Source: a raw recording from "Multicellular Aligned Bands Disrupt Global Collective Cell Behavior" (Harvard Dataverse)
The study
The authors confine primary pig aortic valve interstitial cells to microcontact-printed circular collagen islands, nominally 400 µm across, on polyacrylamide gels of about 20 kPa, and study how the cells behave as a group. The cell type is inferred from the paper; the files are unlabelled.

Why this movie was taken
It is one of a series of untreated islands in standard medium (DMEM, 10% FBS), each imaged about daily on culture days 1-4 so that islands can be compared over time. Names ending -1 and -2 with the same number are two islands cropped from one camera field, not two dishes. Grey is 10x phase contrast, about 1 µm per pixel (inferred); there is no fluorescent marker. The four frames are at 0, 27.5, 50.8 and 80.1 h; the first is about 24 h after seeding. Single cells cannot be followed between frames. The island was relocated and cropped each day, so focus, contrast and position vary; black margins lie outside the camera field. Background was evened out and one fixed contrast applied. Per the paper, medium was changed every 48 h and a caspase dye (not shown) was added before imaging.

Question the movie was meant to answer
How, if at all, do the arrangement, shape and number of cells on a confined island change over four days in culture?

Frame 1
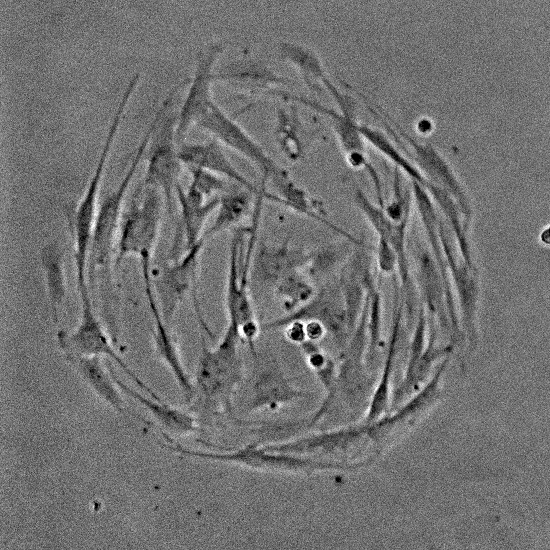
Valve interstitial cells are the fibroblast-like cells that maintain the collagen matrix of the aortic leaflet. In other work they can activate into contractile myofibroblasts, especially on stiff substrates. Here they can grip only the printed collagen disc through integrins, since bare polyacrylamide offers almost no adhesion, so the boundary limits spreading while actomyosin pulls on neighbours and on the deformable gel. The daily images test whether this confined group reorganises, grows or loses cells.

About a day after seeding, the cells have attached, spread and already sensed the edge. Long spindle-shaped cells lie along the perimeter, curving with it and overlapping in a loose band, most densely on one flank. Alignment along an edge is common in confined fibroblasts, probably because a cell there can extend only sideways or inward. Inside, order is weaker: broad, flat cells and thin processes point in several directions, and cell-free gaps remain, so the island is not yet a continuous sheet.

A few rounded, bright-rimmed cells sit on the layer, two of them touching. They could be dividing, dying or poorly attached; phase contrast alone cannot decide. Almost nothing spreads on the surrounding gel, so confinement is holding.

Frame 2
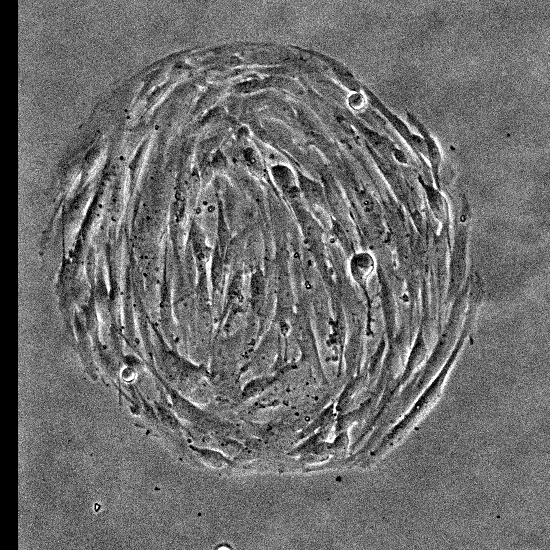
The cells have filled the island and turned a loose group into a nearly continuous, ordered layer. The wide gaps between them are gone, and slender cells lie side by side across the disc. Sharper focus exaggerates the texture but cannot explain the closed gaps. Division in serum, late-settling cells and further spreading could each close them. Cell edges are only about a fifth more frequent than at 0 h, so a gain in cell number is likely but not established.

Edge alignment now forms near-complete arches, probably because crowded spindle cells align with their neighbours by contact. The innermost cells do not follow the rings: they lie mostly along one axis, and outer cells arch around both ends of this core, more clearly at one end. Elongated cells cannot all stay parallel inside a circle, so orientation breaks down at two points, one at each end of the core and roughly two-thirds of the way to the edge. Theory for spindle cells held parallel to the rim of a disc puts the pair close to there, because it costs least bending (PMC8767198).

The outline is still roughly circular, so the layer has not visibly pulled off its island. A few rounded cells are present, one with a long thin process; division or death is still undecided.

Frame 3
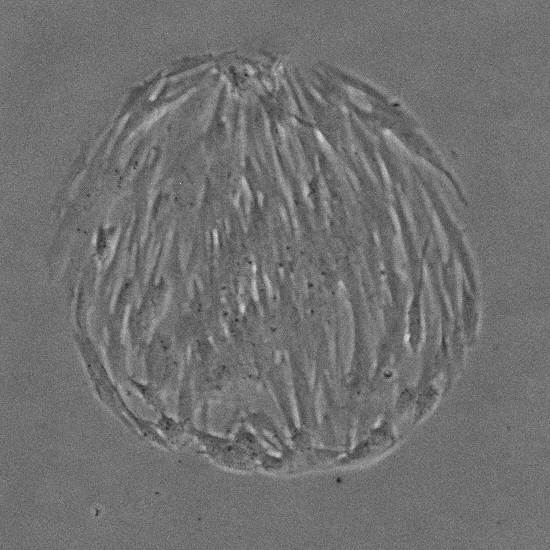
The layer has reorganised from arches around a core into a single, roughly two-poled pattern. Most cells now share the earlier core's axis, bow outward along the flanks and converge tightly at one edge. The opposite pole is less complete: some cells fan toward it, but broad, dark cells still lie along the rim. The arches that capped the core are gone from the tight pole and much reduced at the other, so the two orientation defects have probably moved out to, or close to, the edge.

That goes beyond what edge alignment alone predicts. While rim cells stay parallel to the boundary, bending cost should hold the defects about two-thirds of the way out (PMC8767198). Here the cells at the poles now meet the edge end-on, so the edge has probably lost its hold on orientation there, perhaps because axial pulling or crowding outweighs it. Daily images miss the route.

Most debris on the gel has kept its place, so the island was not simply rotated. The exception is one speck just outside the less complete pole, now about 4 µm closer to the layer, while one beside a flank has not moved. This fits cells pulling the gel inward along their shared axis, though it is a single marker.

Cells remain slender and closely packed, but softer focus prevents a count. Most rounded cells have gone; they may have spread, died or washed off. The nearly circular outline shows the layer is still anchored.

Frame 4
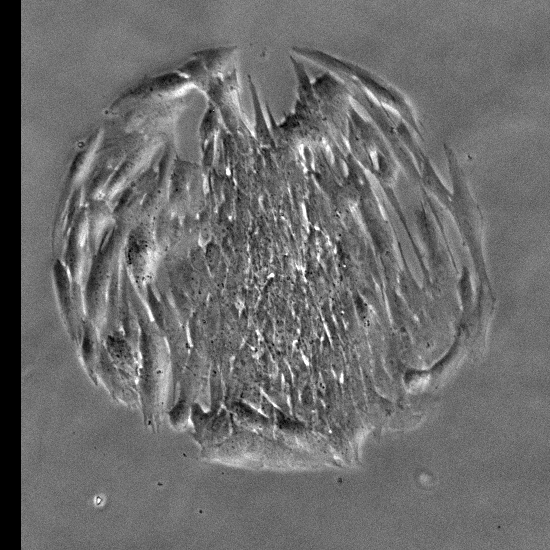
The layer keeps its two-poled axis but has partly lost its hold on the edge, most likely because contraction along that axis overcame adhesion at its ends. Where the cells converged at 53 h, a notch of bare surface about 55 µm wide and 85 µm deep has opened. It did not grow simply by widening the small break beside it, which flank cells now bridge. A second gap lies nearby, and at the opposite pole the rim has receded on either side of one broad sheet that still reaches the boundary. A narrower cleft also separates cells along one flank, so loosening is greatest at the poles but not confined to them.

Curved free edges between pointed attachments suggest tension. Aligned cells pull in the same direction, so stress could concentrate at the poles. The gel speck beyond the sheet has moved part of the way back outward, as expected if pull there slackened when the rim receded, but the shift is only about 2 µm. Death or detachment at the poles would also open gaps, and daily images cannot separate these.

The core has become a dense column of short, closely packed profiles, consistent with cells drawn together, although sharper focus exaggerates its texture. Flank cells stay long and follow the perimeter, but look broader, with slits between them. Density is now uneven; net cell gain or loss is unresolved.

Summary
Valve interstitial cells on an adhesive disc form a mechanically coupled layer: each grips the collagen, aligns with the edge and its neighbours, and probably pulls through actomyosin. At 0 h, about a day after seeding, spindle cells already curved along the perimeter, while interior cells were weakly ordered around open gaps. By 27.5 h the gaps had largely closed, and outer cells arched around both ends of a core aligned along one axis. Orientation broke down at two points roughly two-thirds of the way out, near where edge alignment alone should hold them (PMC8767198). By 50.8 h (labelled 53 h) most cells shared the core's axis and converged tightly at one pole, with a less complete pole opposite. The defects had probably moved to or near the edge, but the route was not imaged. By 80.1 h the axis persisted, but a deep notch had opened at the tight pole and the rim had receded beside a sheet at the other. The core was densely textured, and the flank cells looked broader. Contraction overcoming adhesion is the likeliest cause; local death or detachment remains possible.

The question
This movie answers the question partly. Arrangement clearly changes: partial edge alignment (0 h) becomes arches around an aligned core (27.5 h), then a two-poled pattern (50.8 h) that persists as the poles open (80.1 h). Shape also changes: mixed flat and spindle cells give way to mostly slender ones, then to short core profiles beside broader flank cells, although focus affects these comparisons. Number is not settled. Cells cover more of the island by 27.5 h and have probably increased, but cell edges are only about a fifth more frequent, and later overlap and uneven density prevent a count. Three other untreated islands also settle onto one axis by 50.8 h. Edge loss varies: one stays mostly anchored, one recedes by 80.1 h, and one opens at both ends by 50.8 h and is a compact clump with scattered rim cells by 80.1 h. The ordering is therefore typical of these four islands, the timing of failure is not, and daily frames cannot establish mechanism.

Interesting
1. The layer opened where its cells had converged. On the island that collapsed, gaps at the ends of the axis came first. Valve cell layers on stiff substrates are reported to contract locally and then aggregate, with apoptosis (PMC10778193). Here one gel speck beyond a pole was about 4 µm nearer the layer at 50.8 h and partly back at 80.1 h, which hints at axial pull. The coincidence is clear, the cause only moderately likely. Traction microscopy with frequent imaging, with and without blebbistatin, plus a death marker, would separate tension from cell loss.

2. The final axis appears early. The core's axis at 27.5 h matches the whole layer's at 50.8 and 80.1 h, and a weak bias at 0 h already lies within about 20° of it. In all four islands the early axis is close to that at 50.8 h. An early core may set later order, perhaps through aligned matrix. Confidence is good for the match, low for the cause. Imaging fibronectin and collagen, or disrupting early alignment, would test it.

3. At 80.1 h short, dense profiles fill the core while flank cells stay long. The core may be contracted, multilayered or made of smaller cells. The contrast is clear, its meaning uncertain. Confocal stacks of nuclei, membranes and α-smooth muscle actin, with EdU, would distinguish these.

